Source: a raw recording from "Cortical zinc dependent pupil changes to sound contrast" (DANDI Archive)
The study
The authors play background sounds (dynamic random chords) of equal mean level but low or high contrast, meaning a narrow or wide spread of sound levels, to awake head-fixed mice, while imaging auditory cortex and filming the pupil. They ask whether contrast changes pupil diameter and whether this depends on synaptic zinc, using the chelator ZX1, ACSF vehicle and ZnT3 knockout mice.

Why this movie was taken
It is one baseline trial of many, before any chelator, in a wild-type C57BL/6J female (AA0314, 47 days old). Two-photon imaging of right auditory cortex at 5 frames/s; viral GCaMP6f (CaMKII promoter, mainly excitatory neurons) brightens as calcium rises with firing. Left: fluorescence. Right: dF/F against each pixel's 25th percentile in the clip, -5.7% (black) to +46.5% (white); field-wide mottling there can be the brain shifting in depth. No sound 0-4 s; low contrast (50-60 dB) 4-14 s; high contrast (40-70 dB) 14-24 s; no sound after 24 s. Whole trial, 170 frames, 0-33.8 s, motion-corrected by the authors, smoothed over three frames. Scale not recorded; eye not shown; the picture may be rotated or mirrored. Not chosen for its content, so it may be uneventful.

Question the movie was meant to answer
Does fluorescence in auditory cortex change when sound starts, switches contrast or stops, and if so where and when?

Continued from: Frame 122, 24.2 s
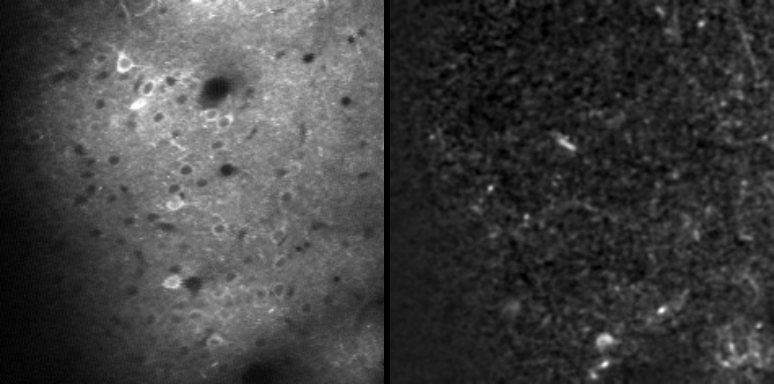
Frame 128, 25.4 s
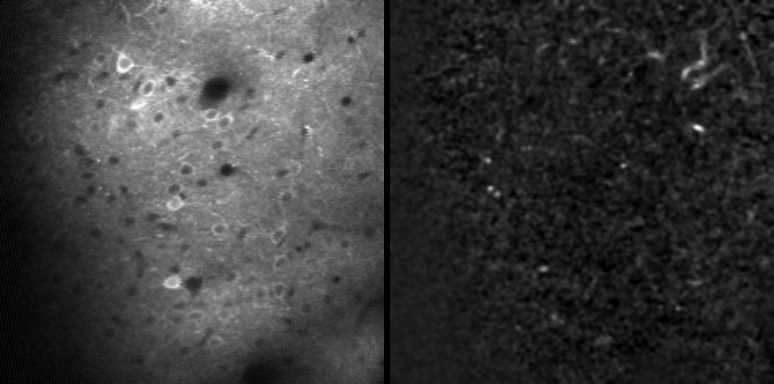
Activity carried over from the sound decays in the first second of silence, and the cell that stayed lit throughout high contrast falls silent with it. That cell near the lower edge drops from about 26% above baseline at 24.2 s to 12% at 25.0 s and 4% at 25.4 s, as GCaMP6f would report once firing ends. It had been at most a few percent above baseline just before the contrast switch and raised ever since, so its activity spans the high-contrast sound. The mid-patch neurite, the bright spots low in the patch and the corner cluster all fade by about 24.8 s. The neuropil shows no collective offset response.

Beyond the large vessel, forked and curving branches appear by 25.0 s, strengthen by 25.2 s and persist, with a compact spot nearby. They are probably dendrites of one cell or processes sharing input. The filled cell below the triangular one dims clearly only at 25.4 s, after they lit, which favours calcium over that depth shift. At a second after offset, spontaneous firing is likelier than a prompt response to the sound stopping.

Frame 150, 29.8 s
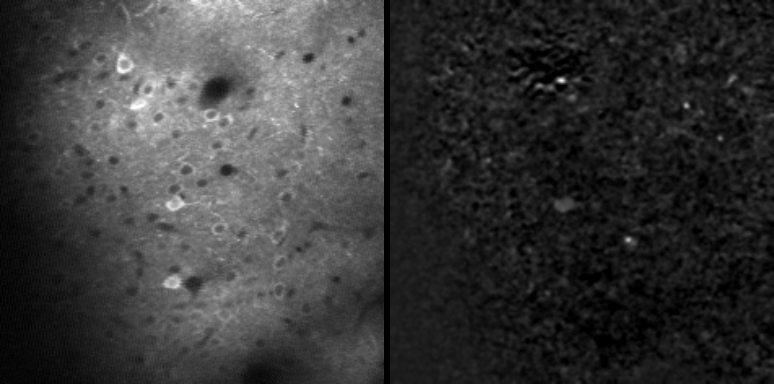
The network settles into sparse activity about two to six seconds after the sound stops, with no delayed collective offset response visible. The forked branches and compact spot beyond the large vessel are gone by 26.2 s, as expected once firing ends. A short curved neurite lights at 27.2-27.6 s, is absent at 28.4 s and returns at about 28.8-29.6 s. Repeated firing would explain this, but so would a plane moving in and out. An oblique process at the far edge lights more strongly between these episodes, peaking at about 28.0 s and gone by 28.6 s, the clearest single-neurite transient of this stretch.

The bright cell in the middle of the patch rises across its whole body to about 11% at 29.6 s and is already falling by 29.8 s, while the other established bright cells show no matching rise. A small burst of spikes is likely, more so than for a rim alone, though a slight focus change could contribute. The lower bright cell showed a smaller, separate rise at 27.4 s.

Fine alternating streaks between the triangular cell and the large vessel, with the ring cell there fainter, suggest local tissue or vessel movement rather than firing.

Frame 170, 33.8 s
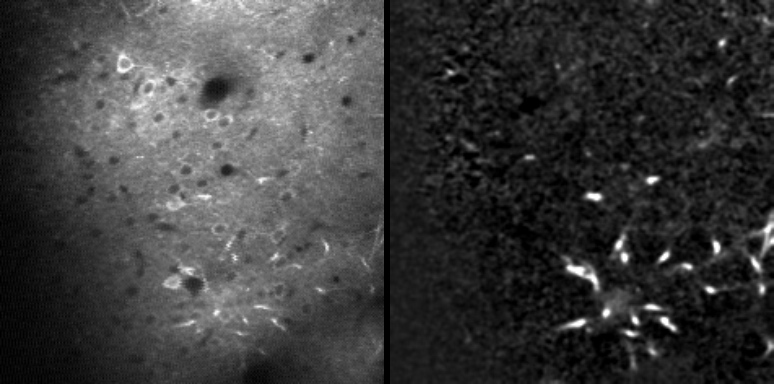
The most extensive bright arbor of the trial flares nearly ten seconds after the sound stops, so it is probably spontaneous. It fires twice. Short neurite segments around a hazy cell-sized patch low in the field, radiating from it like the dendrites of one neuron whose body lies just outside the plane, light from 30.4 s, peak at 30.8 s about 34% above baseline, and are down to 12% by 31.2 s and nearly gone by 31.8 s. After near silence at 33.2 s the same segments light again from 33.4 s and reach about 50% by 33.8 s, when the recording ends, so the second peak may be missed. Nearly all segments of the first episode reappear in the second, which favours one arbor firing two bursts, the second larger.

Branches at the far edge light strongly only in the second episode, perhaps from another neuron. The filled cell below the triangular one fades into the neuropil while other bright bodies hold steady, so movement or a fall in its own calcium may be involved.

Across this single trial, neuropil brightening began sharply at sound onset and at the contrast switch, but smaller, slower rises came without either. No offset response appeared.

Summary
Excitatory neurons in this auditory cortex patch receive sound-driven input through the thalamus, and GCaMP6f reports the calcium that follows spikes and strong dendritic input. In silence (0-4 s), isolated neurites flickered within quiet neuropil. At sound onset the neuropil brightened in almost a single step at 4.2 s, by about 11% low in the patch, kept most of that rise past 7 s and decayed by about 11 s while low contrast continued. At the switch to high contrast (14.0 s) the lower neuropil stepped up by a similar amount but fell back within about two seconds. A smaller, slower rise came at 17.4-18.4 s without a switch. During high contrast, one ring cell probably fired at 19.8 and 23.4 s, and a cell near the lower edge stayed raised from the switch until about 1.4 s after the sound stopped. Activity faded after 24 s. Late in silence, one probable arbor flared at 30.8 s and more strongly at 33.8 s.

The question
The movie answers this partly. Fluorescence rose at sound onset (4.2-5.2 s), throughout the patch but most in its middle and lower neuropil, and at the contrast switch (14.0-14.8 s), mostly in the lower neuropil; 14.2 s shows the latter best. Both rises fit a step within one frame of the sound change. The faint brightening at 13.8 s is what three-frame smoothing carries back, and the gain at onset came with almost no dimming, so a sound-evoked calcium rise is likely. It is not proven: some change of plane or movement may be mixed in, and a rise about two thirds as large came at 17.4-18.4 s during steady high contrast. At offset (24.0-24.6 s) existing activity decayed, with no collective response. Low contrast was followed by a slowly decaying neuropil rise lasting several seconds; high contrast by a brief one plus lasting activity in a single cell. Single trials from other mice in this dataset vary: one wild-type mouse brightened at sound onset, another at its low-to-high switch but not at onset, and several after offset. One trial cannot establish an effect of contrast.

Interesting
1. Segments radiating around a hazy cell-sized patch lit at 30.8 s (about 34%) and 33.8 s (about 50%, still rising). They may be dendrites of one neuron with its body out of plane, firing two bursts of different size. I am fairly confident in shared activity, less in a single cell. The pupil record is at its widest in the last two seconds, so arousal or movement may contribute. Fast volumetric imaging with sparse labelling could trace the arbor.

2. One ring cell brightened at 19.8 and 23.4 s while its close partner barely changed. Neighbours may differ in sound tuning or excitability. I am fairly confident in the selective activity, but not in its link to sound. Repeating identical chord sequences would test whether it fires at the same chords.

3. The cell near the lower edge was visible but quiet before the switch, stayed 13-48% above baseline for all ten seconds of high contrast, and returned to baseline after offset. It may prefer the louder or more variable chords. Confidence in its activity is fairly high, in its preference low. Trials in the reverse order, high then low contrast, would test it. A long, thin process that lit near 4.0, 14.0 and 17.8 s could be followed the same way.

